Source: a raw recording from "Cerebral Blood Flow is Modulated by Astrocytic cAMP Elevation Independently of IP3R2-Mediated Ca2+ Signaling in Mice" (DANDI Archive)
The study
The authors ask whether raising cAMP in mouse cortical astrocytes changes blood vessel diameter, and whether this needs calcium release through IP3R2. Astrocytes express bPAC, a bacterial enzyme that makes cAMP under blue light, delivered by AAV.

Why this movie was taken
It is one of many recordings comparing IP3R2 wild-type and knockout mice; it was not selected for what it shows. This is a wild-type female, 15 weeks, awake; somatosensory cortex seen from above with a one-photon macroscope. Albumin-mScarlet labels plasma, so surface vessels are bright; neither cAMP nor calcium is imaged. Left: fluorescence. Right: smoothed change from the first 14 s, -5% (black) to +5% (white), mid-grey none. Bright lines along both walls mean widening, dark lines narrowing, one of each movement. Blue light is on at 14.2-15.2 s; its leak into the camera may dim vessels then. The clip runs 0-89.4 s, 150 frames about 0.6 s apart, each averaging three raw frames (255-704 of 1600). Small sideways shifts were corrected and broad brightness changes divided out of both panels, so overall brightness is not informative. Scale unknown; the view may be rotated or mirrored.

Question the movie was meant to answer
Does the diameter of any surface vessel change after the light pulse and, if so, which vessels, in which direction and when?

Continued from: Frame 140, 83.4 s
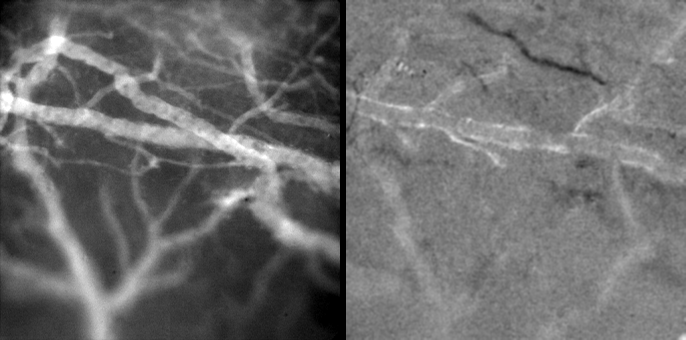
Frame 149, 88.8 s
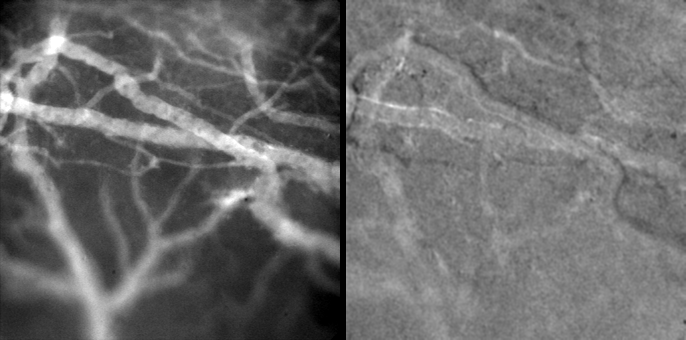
The crossing artery undergoes its largest and longest dilation of the recording so far. Bright lines flank both walls most strongly at 84.0-85.2 s, when the trunk is about 7-9% wider than at rest, remain clear at 86.4 s at about 8%, then weaken until mainly an upstream stretch of upper wall is left at 88.8 s, at about 3-4%. At about 5 s with a gradual decline, this outlasts the roughly 2 s episode near 59 s, as prolonged smooth-muscle relaxation during arousal or locomotion might. The main venous trunk keeps its width. The dilation comes 70 s after light and resembles the shorter pre-light episode, so evoked cAMP is an unlikely specific cause.

The thin branch and the deeper vessel below the curve dim together at 85.2 and 87.0 s and recover between, so either the arterial tree wavers or slight tissue movement is superimposed. The diagonal trunk gains a dark upper edge and faintly bright lower edge from 85.2 s, indicating displacement, as the curve's one-sided dark edge does at 88.8 s.

In the upper thin vessel, darkness clears by 85.2 s, returns at 86.4 s, lies mainly beyond the junction at 87.0 s, and gives way to brightness by 88.8 s. A passing red-cell-rich column fits.

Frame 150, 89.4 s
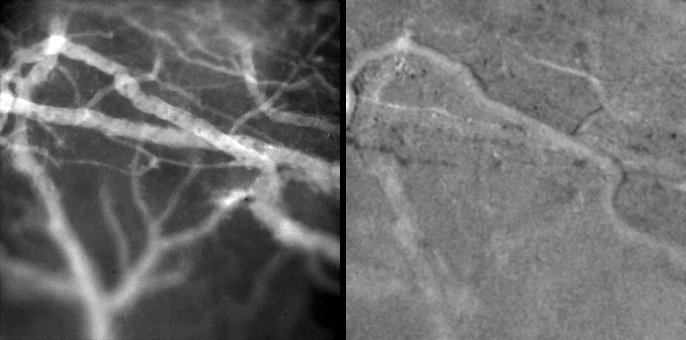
The diagonal trunk and its curve probably fill again with plasma-rich blood as the recording ends. Within 0.6 s the lumen brightens almost continuously from the arch beyond the first bend into the curve. The dark upper edge shrinks to a short stretch near the bend, so the displacement there is partly resolving. No paired wall lines appear, and this same pattern preceded the light.

The crossing trunk's brief dilation is essentially over: its upper-wall line thins and the faint lower one is lost.

In the upper thin vessel, plasma signal clears upstream and reaches the junction, while the daughter branch running toward the diagonal trunk turns dark. A red-cell-rich column ahead of plasma-rich blood would fit, though narrowing or defocus of that branch is possible. One venous limb stays faintly bright without widening.

Over 75 s after bPAC activation, no surface vessel shows a sustained diameter change clearly attributable to astrocytic cAMP; one recording cannot exclude a small effect.

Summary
Pial arteries set their calibre through smooth-muscle tone, which neurons, endothelium and astrocytes can adjust. Here the light pulse should raise astrocytic cAMP through bPAC. The network was already fluctuating before it. The crossing trunk, an artery by its behaviour, dilated repeatedly with its side branches: about 2% at 3.0 s, 7% at 11.4 s, 3% at 31.8 and 49.2 s, 5% at 59 s, 4% at 71-73 s and 7-9% at 84-86 s, with smaller rises near 17.4 and 37.8 s. Between these it sat up to 2% below rest. Tissue movement accompanied the 10 and 72 s episodes, but the veins kept their width. During the light at 14.2-15.2 s, vessels dimmed, probably from light leak. The diagonal trunk and its curve, probably a vein, repeatedly brightened across the lumen (0, 14, 36, 41, 52, 62, 76 and 89 s) through changing plasma content, usually 2-4 s after an arterial dilation. The upper thin vessel swung between dark and bright throughout. The venous tree did not widen.

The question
The movie answers only partly. No surface vessel shows a sustained diameter change clearly tied to the light. Two weak changes in the crossing artery have suitable timing: a slight widening of about 2% peaking near 17.4 s, 3 s after light onset, and shallow, uneven narrowing of 1-2% at 20-30 s. Neither exceeds the swings seen before light (2% at 3.0 s, about 1.5% narrowing at 14.4 s), so I cannot assign them to cAMP. Arteries in another wild-type animal and in an IP3R2 knockout from the same series also brightened at 15.6-16.8 s, while a second recording of this mouse widened only at 19.2 s. A fast response to the flash itself is therefore possible and would need averaging over trials. The larger dilations at 59, 71-73 and 83-88 s are late and resemble the pre-light one at 11 s. One trial cannot exclude a small response or test IP3R2 dependence.

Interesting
1. The crossing artery and its branches dilate together at least six times, once strongly before light, at intervals of roughly 6-14 s. Vasomotion (0.05-0.25 Hz in awake mice [PMC12361817]) and arousal or locomotion could both contribute. Confident that the dilation is real, since separate stretches agree, edges do not blur and veins do not change; unsure of the cause. Pupil, running and blood-pressure recordings, with no-light trials and bPAC-free controls, would separate these.

2. The diagonal trunk and curve brighten without widening, usually 2-4 s after an arterial dilation, and the curve follows the trunk by about 1 s. The red-cell fraction of venous blood may swing as each arterial surge drains toward the curve. Fairly sure of the timing; less sure of the cause. Labelling red cells as well as plasma, with axial tracking, would test this.

3. The upper thin vessel darkens just before or during most larger arterial dilations (10, 48, 58, 72 and 83 s), and bright and dark stretches advance along it and divide unequally at its junction. Red-cell-rich blood may surge through it and partition unevenly. Moderately sure, although 0.6 s sampling misses most cell transit. Fast two-photon line scans in parent and daughter branches would measure flux.

